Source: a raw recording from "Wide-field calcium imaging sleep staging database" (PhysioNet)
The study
A collection of GCaMP recordings from 12 mice, sampled at 16.81 Hz and scored by the authors in 10 s epochs as wake, NREM sleep, REM sleep or artefact. It pairs cortex-wide calcium signals with sleep-state labels.

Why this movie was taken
It is one minute of one recording among many, picked to hold a change of state if there was one; nobody chose it for what it shows, and it may be uneventful. The authors scored all six 10 s epochs as awake. It is live widefield imaging of the whole dorsal cortex, one panel, front of the brain apparently up; single cells are not resolved. Grey level reports GCaMP signal change as processed by the authors: mid-grey is baseline, white +2.8%, black -2.8%, with one contrast for the whole movie; outside the brain is black. The whole-brain mean appears to have been removed, so shared slow waves are hidden and regions can look opposed. 504 frames cover 0 to 60 s, each the mean of 2 (about 0.12 s per frame). Enlarged 4-fold; spatial scale not recorded. No stimulus is mentioned.

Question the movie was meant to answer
How does calcium signal vary across the dorsal cortex over this minute, where and when, and does its pattern change between epochs?

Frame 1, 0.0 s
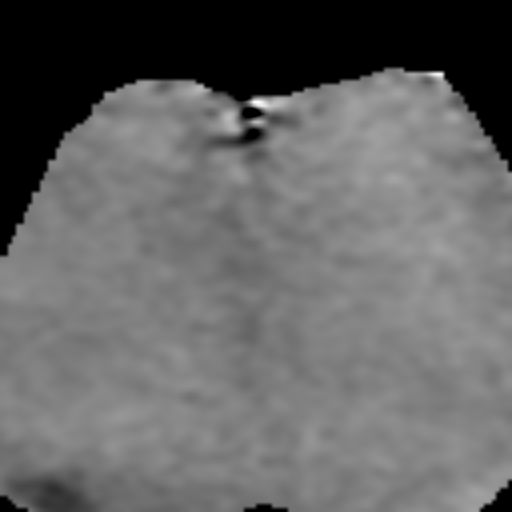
The two cerebral hemispheres lie side by side here, with frontal and motor cortex toward the front, somatosensory cortex to the sides, and retrosplenial and visual cortex toward the back. When neurons fire, calcium enters through voltage-gated channels and brightens GCaMP, so each patch sums the recent activity of many cell bodies and much neuropil. Callosal and shared thalamic input usually make mirror-image areas rise together. In other work, waking cortex shows shifting regional activity tied to whisking, movement and arousal, whereas NREM brings large slow waves. This minute, scored awake throughout, tests which areas rise and fall, and whether that pattern changes between epochs.

At this moment no cortical area stands out as strongly active: most of both hemispheres sits near baseline, with only a slight dip along the midline and a faintly higher signal laterally, more evident in one hemisphere. Because the whole-brain mean was removed, this evenness cannot show that cortex is quiet; a shared rise would be hidden. The strong, sharply paired extremes at the frontal midline are probably a large vein or slight brain motion rather than neuronal firing, since they are so small and abruptly opposed. The low patch at one posterior corner could be local activity or an edge effect.

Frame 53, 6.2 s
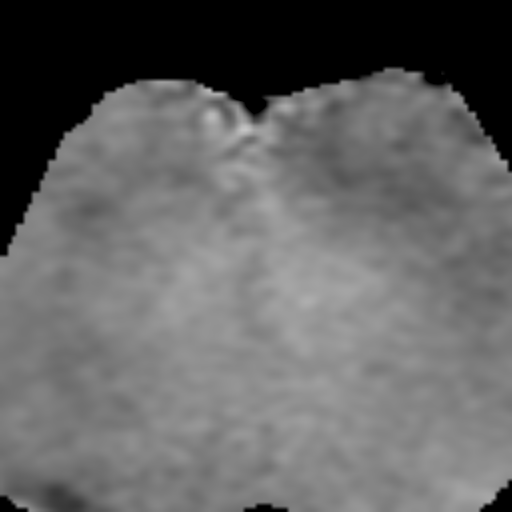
Anterior-lateral cortex in both hemispheres becomes relatively active from about 4.5 to 5.3 s, roughly 0.5% above baseline, then falls below the rest as medial cortex behind it, probably medial motor and sensorimotor areas, rises by about 0.7%. The medial rise starts in one hemisphere near 5.8 s and is fully paired by 6.1 s. For the first four seconds or so the regions stay close to one another, so this is the first clear regional event. Its bilateral layout suggests shared callosal, thalamic or arousal-related drive, and its speed fits GCaMP following a brief burst of firing. In other work, anterior-lateral motor cortex is active around licking and jaw movements; a small face or body movement is a guess here, since behaviour is not shown. With the global mean removed, the anterior dip may mean only that other areas rose more. The order, lateral front then medial, could be successive recruitment of areas or a spreading wave.

The frontal midline keeps flipping between extremes, supporting a vessel or motion source. The posterior corner stays about 1.2% low throughout, so a static source such as an edge, vessel or offset now looks likelier than local firing.

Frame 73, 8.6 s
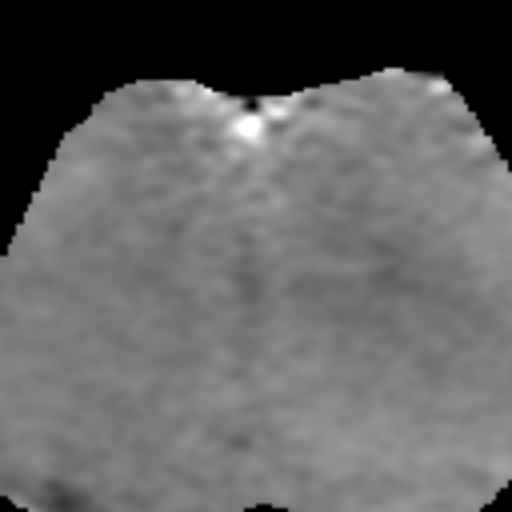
Relative activity passes from medial sensorimotor cortex to posterior cortex, then evens out. The medial rise fades to near baseline by about 6.9 s as posterior areas come up on both sides. At 7.1 s one hemisphere's posterior-lateral cortex, probably visual or neighbouring association cortex, jumps within about 0.1 s to almost 1%, and parietal and sensorimotor cortex rise with it, more weakly across the midline. It halves by about 7.6 s and is nearly gone by 8.2 s, a fast rise and smooth fall that fit a brief burst of firing followed by calcium clearance and GCaMP decay. The asymmetry suggests that local or one-sided input added to a shared drive.

The whole sagittal sinus line and the posterior midline dip in the same tenth of a second. Blood absorbing light could do this, but so could the subtraction: if much of cortex rises together, a vein that carries no GCaMP falls when the mean is removed. The frontal midline swings from low to mostly high, still too compact and extreme to read as firing.

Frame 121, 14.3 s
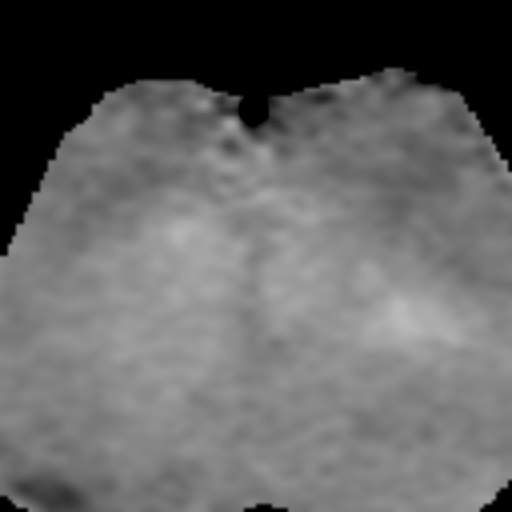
Anterior-lateral cortex rises on both sides before each sensorimotor rise here, so the order near 5 to 6 s recurs. It is about 0.5% up at 9.7 s and sensorimotor cortex follows at 10.5 s; it is up again at 12.9 and 13.7 s, by 0.6 to 0.7%, and sensorimotor cortex follows by 14.2 s as anterior cortex drops. Nothing clearly new follows the epoch boundary at 10 s, so this looks like a recurring waking pattern. A face or body movement that engages motor areas first and brings back limb and trunk sensation next is a plausible cause, though behaviour is unseen and mean subtraction can deepen the opposition.

The hemispheres also differ. One has a broad medial low at 12.4 s, a raised far lateral edge at 13.4 s, then by 14.2 s a compact lateral rise, probably in somatosensory cortex and perhaps its whisker area.

The frontal midline turns sharply low at both sensorimotor rises, so motion or blood-volume change may contribute to the anterior dip.

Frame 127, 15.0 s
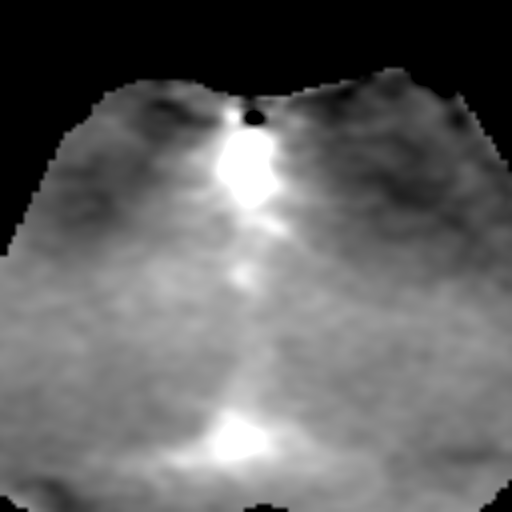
Blood in the large dural veins probably changes abruptly here, on top of a recurring sensorimotor rise. By 15.0 s the signal saturates at the frontal midline and at the posterior midline, where it spreads sideways in short wings, with a fainter line between. That layout matches the superior sagittal sinus and its junction with the transverse sinuses better than any cortical area, and the main jump takes only about 0.1 s. A sudden movement or strain could shift venous blood or the brain; blood absorbs light, and imperfect haemoglobin correction could give either sign. Firing in medial frontal and retrosplenial cortex may contribute but cannot be separated.

Before the jump, the lateral somatosensory patch fades within about 0.3 s, and sensorimotor cortex rises in the opposite hemisphere, then on both sides by 14.9 s. Anterior-lateral cortex falls progressively from 14.8 s; mean subtraction probably deepens this, so it need not mean neurons fell silent.

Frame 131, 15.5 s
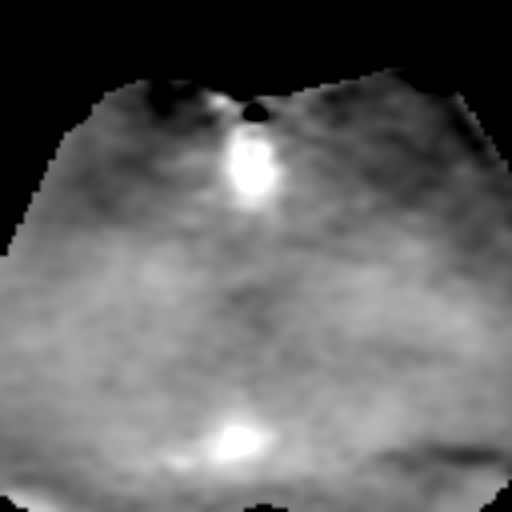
The midline disturbance begins to subside in its middle while relative activity moves outward and backward over cortex on both sides. Medial sensorimotor cortex falls by more than half from its 14.9 s peak, lateral sensorimotor cortex climbs to about 0.6%, and posterior-lateral cortex rises from baseline to about the same level by 15.5 s. This spread is broad, paired and gradual, so it probably reflects firing that reaches further limb, trunk and visual or association areas, although falling blood volume would also raise the signal. Anterior cortex stays low, near -1%.

The signal along the sinus line holds until 15.3 s, then is gone by 15.4 s, leaving central medial cortex slightly below its neighbours. The frontal midline shrinks at 15.4 s but partly regrows by 15.5 s, and the posterior side wings widen before they retract. Such stop-and-go change within tenths of a second suits shifting venous blood or small brain movements better than GCaMP decay, which should fall smoothly; continued movement or strained breathing is a guess. A narrow low band that deepens near one hemisphere's posterior edge may be a transverse sinus.

One posterior corner switches from low to high, so a fixed edge effect cannot explain it; motion or a vessel is likelier.

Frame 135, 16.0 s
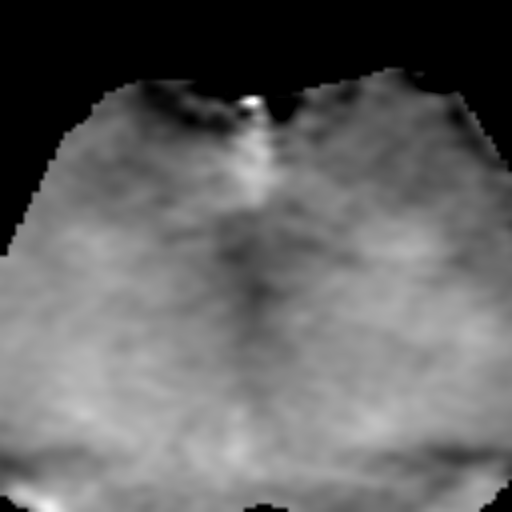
Posterior-lateral cortex, probably visual and association areas, becomes the most active cortex on both sides, reaching about 1% in one hemisphere and 0.8% in the other by 16.0 s, while anterior cortex climbs back toward its neighbours. Lateral sensorimotor cortex stays moderately high, with a compact patch clearer in one hemisphere, and medial sensorimotor cortex has fallen to baseline. Sustained firing behind the earlier sensorimotor rise, perhaps from arousal during a movement, would fit this slow paired build-up; slower blood-volume change is the alternative, and mean subtraction may share in the anterior recovery.

The venous or movement disturbance along the midline largely dies away. The posterior midline and its side wings surge once more at 15.6 s, then lose about two thirds of their signal by 16.0 s; the frontal midline shrinks and breaks up over the same 0.4 s. The renewed surge and joint loss at both ends favour shifting blood or a brain settling after movement over GCaMP decay.

From 15.7 s a low strip deepens along the central midline, and by 16.0 s low bands mark both posterior-lateral edges. This pairing strengthens the transverse sinus reading, so the strip is probably sinus blood absorbing light, though quieter medial cortex could contribute.

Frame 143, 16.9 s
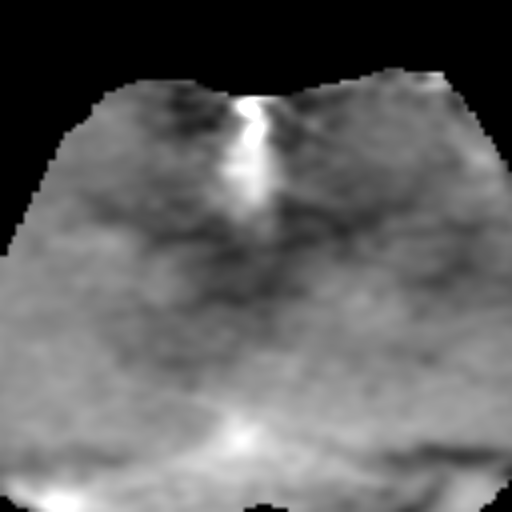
A second venous or movement disturbance probably strikes between 16.6 and 16.9 s, while medial sensorimotor cortex drops well below its neighbours. The frontal midline and posterior sinus junction rise together over about 0.3 s, having flickered together before it, which points to one shared source along the sinus. One hemisphere's anterior-lateral edge has turned from low to high over this interval, as a small brain shift would cause.

The central low starts as a narrow strip, is deepest near 16.6 s, and by 16.9 s spreads into a broad wedge over medial cortex on both sides, to about -0.8%, reaching farther back in one hemisphere. Sinus blood alone, which I favoured earlier, no longer explains that width; blood flowing into medial cortex after its rise at 14.9 s, or reduced medial firing, may contribute, and mean subtraction could exaggerate it. In other work, fluorescence that does not depend on activity also shifts by about 1% around locomotion, through blood absorbing light (PMC12119086), so a change this size need not be neuronal.

Posterior-lateral cortex peaks at 16.3 s, about 1% on both sides, then halves by 16.9 s, and lateral somatosensory cortex loses its earlier prominence, so the paired activity of the last two seconds is fading.

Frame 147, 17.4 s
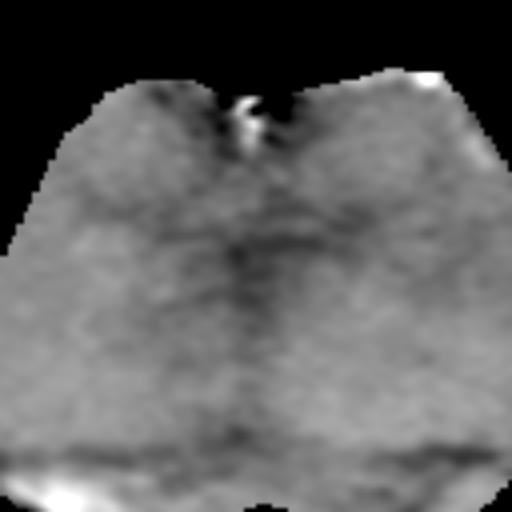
The second venous or movement disturbance subsides, but medial sensorimotor cortex stays low. The posterior sinus junction and the rear of the frontal midline fall in step, both mostly gone by 17.1 s, flicker up slightly at 17.3 s, and are about 0.7% below baseline by 17.4 s. Only the frontal tip holds on, until 17.3 s, before it breaks up as its flanks turn low. That shared stuttering again suits blood or brain displacement better than GCaMP decay. One hemisphere's anterior-lateral edge stays high, so the brain may not have fully settled.

Medial cortex recovers only a little, from about -0.75% to about -0.5% on both sides, with thin low branches reaching into one hemisphere. These are probably pial veins draining to the sagittal sinus, which strengthens a vascular share in the low: a blood-filled surface network would outlast a movement, whereas a brief pause in firing should not. A longer fall in medial firing remains possible. Anterior cortex evens out, and posterior-lateral cortex keeps about half its earlier rise on both sides. No new regional burst is evident.

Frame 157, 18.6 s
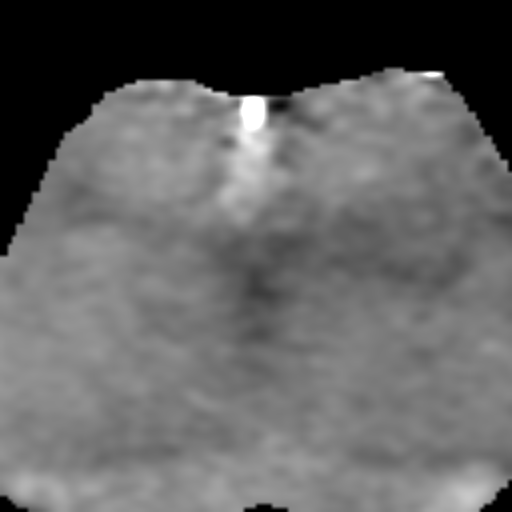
Medial frontal cortex on both sides of the midline becomes relatively active, building over about a second while the venous or movement disturbance settles elsewhere. A faint rise behind the frontal midline is present by 17.7 s, fluctuates, and by 18.6 s forms a continuous strip reaching back toward the central low. Its graded build-up fits firing in medial motor or cingulate cortex better than the earlier jumps did. The saturated tip, which grows mainly from 18.0 s, is still probably vessel or motion signal, and the strip could be its extension. Unlike in the two previous surges, the posterior sinus junction does not brighten, so the source now looks more local.

Central medial cortex stays low, and sensorimotor cortex in one hemisphere sits below its counterpart. Thin curved lines at 17.8 and 18.3 s suggest pial veins, but the broader low at 18.6 s could include reduced firing. Posterior cortex evens out, and the transverse sinus bands fade.

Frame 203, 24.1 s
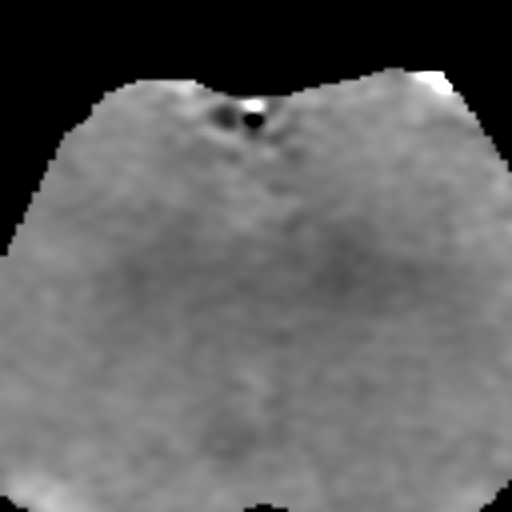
Sensorimotor cortex stays below its neighbours for most of this interval, interrupted by one brief paired rise. The low left after the midline disturbances eases through 20 s, more in one hemisphere. Then, at 20.6 s, strips of medial sensorimotor cortex on both sides of the midline rise by 0.4 to 0.6% above their recent level, and within a second they sink again, reaching about -0.5 and -0.75% by 24.1 s. The brief rise fits a burst of limb and trunk firing. The return to a paired, broad low fits reduced firing there, perhaps as the animal grew stiller, or blood inflow absorbing light; mean subtraction could contribute.

The central sinus strip follows its own course, climbing steadily from about -1% to -0.4% with little trace of these events. Such a slow recovery favours blood volume over firing.

Posterior-lateral cortex is modestly raised, in one hemisphere at 20.4 s and both at 21.4 s, probably in visual or association areas, then evens out. Medial frontal cortex loses most of its rise between 19.6 and 20.4 s; a weak remnant persists at 21.4 s without the saturated tip, so my idea that it merely extends the tip is weakened. No lasting change of pattern accompanies the 20 s epoch boundary.

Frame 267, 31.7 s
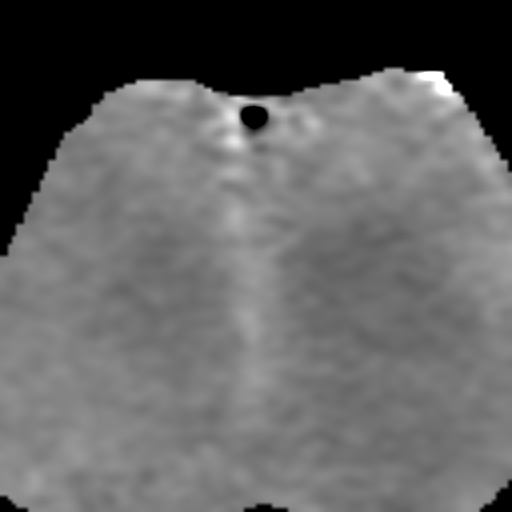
Sensorimotor cortex on both sides remains below its neighbours throughout, with only brief relief, so the low at 24.1 s belongs to one prolonged state. It is lifted for half a second around 25.2 s, is deepest at 26.4 s (about -0.75%), weakens near 28.5 to 29.3 s and deepens again, staying 0.3 to 0.5% low at 31.7 s. Lasting reduction of drive to limb and trunk areas would fit, as would extra blood in the tissue after movement.

The relief comes with another venous or movement disturbance. Between 24.9 and 25.2 s the posterior sinus junction falls to -1.3% and one transverse sinus band darkens with it, while the opposite posterior corner and one anterior-lateral edge rise, as a small brain shift would cause. At 26.0 to 26.3 s the junction rebounds above baseline.

At 27.9 s anterior-lateral cortex is relatively active, much more in one hemisphere, and is even again by 29.2 s. That suggests a brief motor or face-related burst, perhaps sharpened by mean subtraction.

The central midline crosses baseline near 26.9 s and forms a long raised strip by 30.4 s. This continues the steady climb since 16.6 s, so slow emptying of the sagittal sinus is likelier than cingulate or retrosplenial firing. The pattern spans the 30 s boundary without a clear switch.

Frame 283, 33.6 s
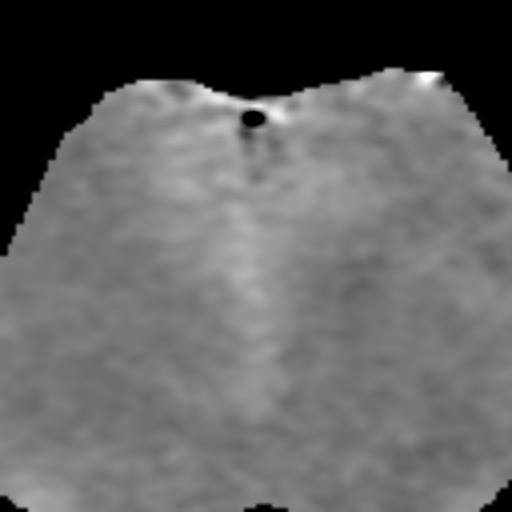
Activity shifts from anterior-lateral cortex, mainly of one hemisphere, to medial frontal cortex on both sides, and the paired sensorimotor low largely lifts. The lateral edge of that hemisphere is raised by 32.1 s; the rise then builds forward and inward for about a second and peaks near 0.9% at 33.2 s, with a weak partner across the midline, probably in face-related somatosensory or lateral motor cortex. It collapses by 33.4 s, and by 33.6 s medial frontal cortex is up by nearly 0.6% on both sides. This recalls the lateral-to-medial change near 5 to 6 s. Successive recruitment during a small face or body movement is a guess. The lateral patch fades where it stands rather than moving visibly inward, which favours recruitment over one spreading wave.

Sensorimotor cortex stays low on both sides until 33.3 s, fluctuating in depth, so its recovery may share the same change in drive, sharpened by mean subtraction. The central midline strip persists while these areas change, favouring slower sinus blood over shared firing. A posterior midline dip comes and goes between 32.0 and 32.9 s, and is probably vascular too.

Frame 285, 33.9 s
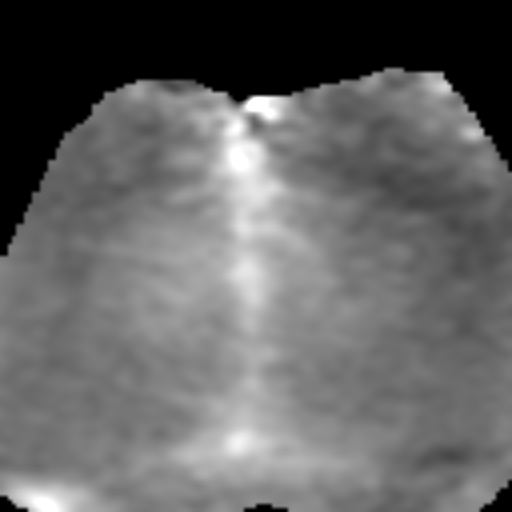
A third venous or movement disturbance probably begins here, following the anterior-lateral burst at 33.3 s by about half a second. That order would suit cortical activity around a face or body movement which then shifts blood or the brain, but behaviour is unseen. The frontal midline flips from dark to bright by 33.8 s, and by 33.9 s the whole sagittal sinus line is raised, together with its posterior junction and short side wings. Thin branches curving off it suggest pial veins. The front leads by one sample, unlike the joint onset near 16.8 s.

Medial sensorimotor cortex also rises modestly on both sides, more in one hemisphere, while anterior-lateral cortex falls, most strongly in the hemisphere that had just been active. This repeats the arrangement at 15.0 s. The broad rise may include limb and trunk firing, whereas the drop could combine GCaMP decay, blood absorption and mean subtraction. The midline strip I called slow at 33.6 s can evidently also change fast.

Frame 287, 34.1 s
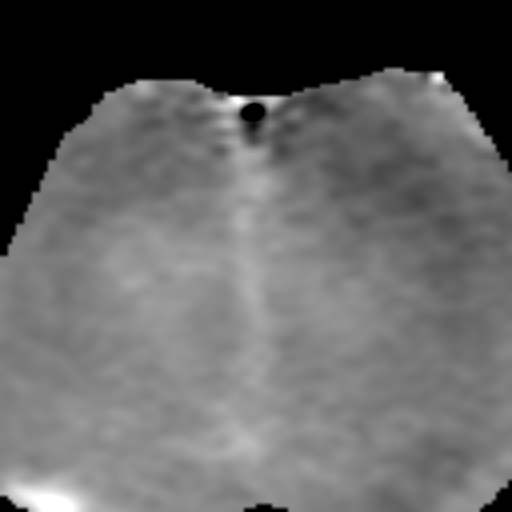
The third venous or movement disturbance is already subsiding, while the paired sensorimotor rise fades somewhat more slowly in one hemisphere. The frontal midline flips from high to a saturated low spot by 34.0 s, and the low then lengthens backward. Behind it, the sagittal sinus line dims steadily to a faint strip, and its posterior junction stays bright at 34.0 s before halving by 34.1 s. Calcium clearance could dim the line this fast, but not reverse the frontal tip so abruptly, so shifting blood or brain position remains likelier there.

Sensorimotor cortex is modestly raised on both sides at 34.0 s, after the vein-like branches have weakened, which strengthens the case for limb and trunk firing. By 34.1 s the rise is flatter and reaches farther laterally in one hemisphere, but it and the midline are declining together, so a shared vascular part is not excluded. Anterior-lateral cortex stays low, more so in the hemisphere that was active at 33.3 s. Its persistence as the midline fades suggests mean subtraction of that surge is not the main cause.

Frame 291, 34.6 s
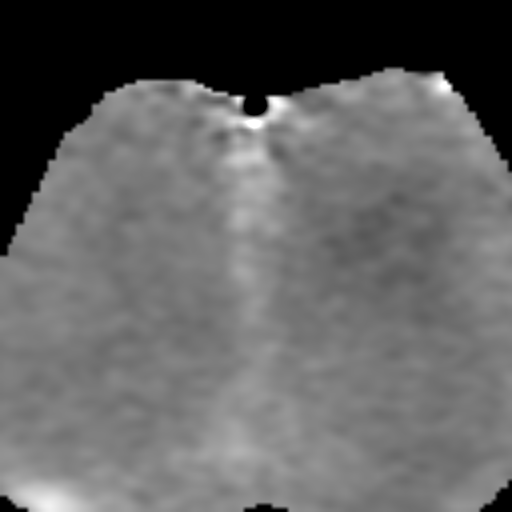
The paired sensorimotor rise fades by 34.4 s, leaving an imbalance between the hemispheres. Limb and trunk neurons probably returned toward their earlier firing rate, since a smooth loss over about 0.3 s fits calcium clearance and GCaMP decay. Anterior cortex recovers on one side, but in the hemisphere active at 33.3 s the low weakens, then deepens again farther back and inward, reaching lateral sensorimotor cortex by 34.6 s. That shift suggests firing fell below its neighbours after the burst, perhaps through local inhibition or reduced thalamic drive. Delayed blood inflow, which absorbs light, could look similar.

The midline strip thins at 34.4 s, then strengthens and widens in its frontal half by 34.6 s, so the third disturbance did not simply subside as I wrote. The frontal tip stays saturated low and gains a bright rim, consistent with a displaced vessel edge. The wider strip behind it may include medial frontal firing, as at 18.6 s, but its continuity with the sinus line leaves this unresolved.

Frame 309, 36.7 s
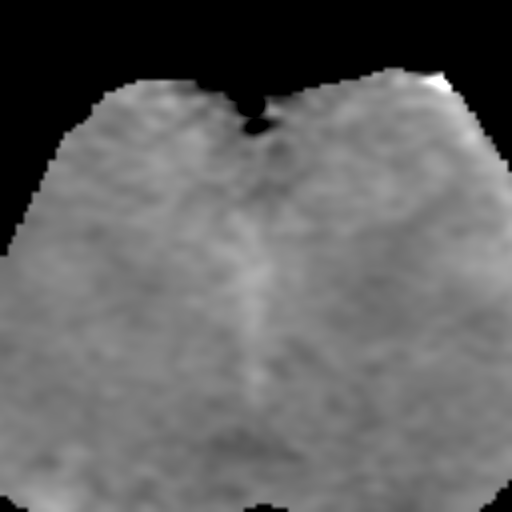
Sensorimotor cortex on both sides drops below its neighbours again, about a second after its paired rise at 34.0 s. The low that was one-sided at 34.6 s appears in both hemispheres by 34.9 s, is deepest near 35.1 s (about -0.6 and -0.8%), stays deeper in the hemisphere that burst at 33.3 s, remains as paired patches at 36.0 s and is gone by 36.7 s. This pairing weakens my suggestion of local inhibition after that burst; a shared fall in drive to limb and trunk areas fits better. Blood inflow is a strong alternative, because in other work it typically peaks about a second after firing, and the deeper lows near 22 and 26.4 s also came one to two seconds after brief sensorimotor rises.

Far lateral cortex in the deeper hemisphere is relatively raised at 35.0 s, probably partly by mean subtraction. The frontal half of the midline strip fades by 36.0 s while its central part persists, and the posterior sinus junction turns low by 36.4 s, so these vascular-looking segments change separately.

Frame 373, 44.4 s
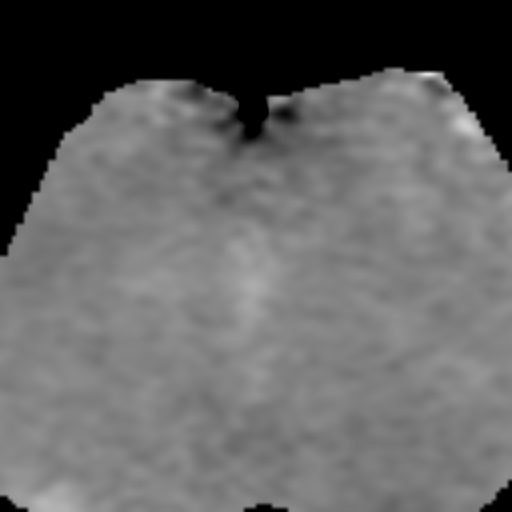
Cortex alternates between front-weighted and back-weighted activity, with near-even moments between. The clearest event is a paired anterior-lateral rise of about 0.5% that builds from 38.3 s and peaks near 38.8 s, while sensorimotor cortex behind it sinks to about -0.4 and -0.6%. Both are back near baseline by 39.5 s. By 40.6 s frontal areas are relatively low and posterior cortex higher, more on one side. From 42.9 to 44.0 s anterior-lateral cortex is raised again, up to about 0.4%, and the low behind it reaches back toward posterior cortex at first. All is nearly even at 41.9 and 44.4 s.

Shifting thalamic and callosal drive, perhaps tied to small face movements and arousal, could produce this, but mean subtraction sharpens the opposition and blood volume could share in the lows. The 38.8 s rise ends within about half a second, which fits a short burst of firing followed by calcium clearance.

The central midline strip outlasts every swing, again favouring a slow sinus-blood component over shared firing. The prolonged sensorimotor low that had dominated since 16.6 s does not return after the dip at 38.8 s. The 40 s boundary brings no abrupt change, consistent with continued wake.

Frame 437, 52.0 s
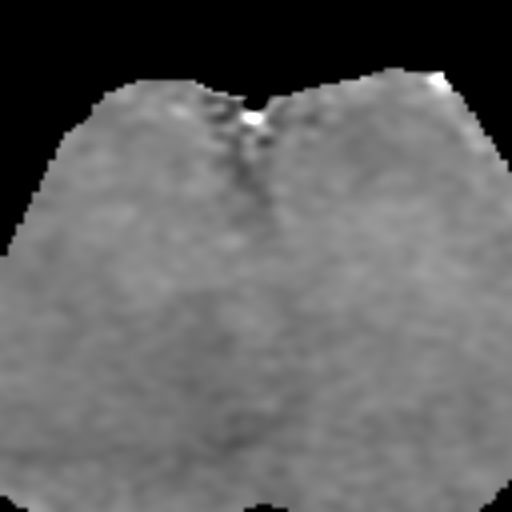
Medial parietal cortex on both sides, probably with hindlimb sensorimotor areas, is briefly active at 47.4 to 47.6 s, by about 0.6 and 0.5%, and is nearly even again within half a second. The paired, compact rise and quick loss fit a burst of firing followed by calcium clearance, in cortex that is otherwise almost level here.

Anterior-lateral cortex is low at 45.7 s, mainly in one hemisphere, while that hemisphere's posterior-lateral cortex is modestly raised. It rises later, near 48.7 s on both sides and at 51.2 to 51.4 s mainly on one, with weak sensorimotor lows behind it. At 51.5 s sensorimotor cortex rises on both sides by about 0.3% just as the posterior sinus junction drops to about -1.4%, recovering over roughly half a second; a narrow oblique low runs back from the frontal midline. This resembles the dips near 7.1 and 25.1 s, so a small movement, shifting sinus blood, or subtraction of a shared cortical rise could explain it.

The central midline strip, raised since about 26.9 s, weakens from about 47 s and is barely visible by 52.0 s. The slow loss fits blood refilling the sagittal sinus and absorbing more light. The dip follows the 50 s boundary, but the strip's fading began earlier, so neither marks a state change.

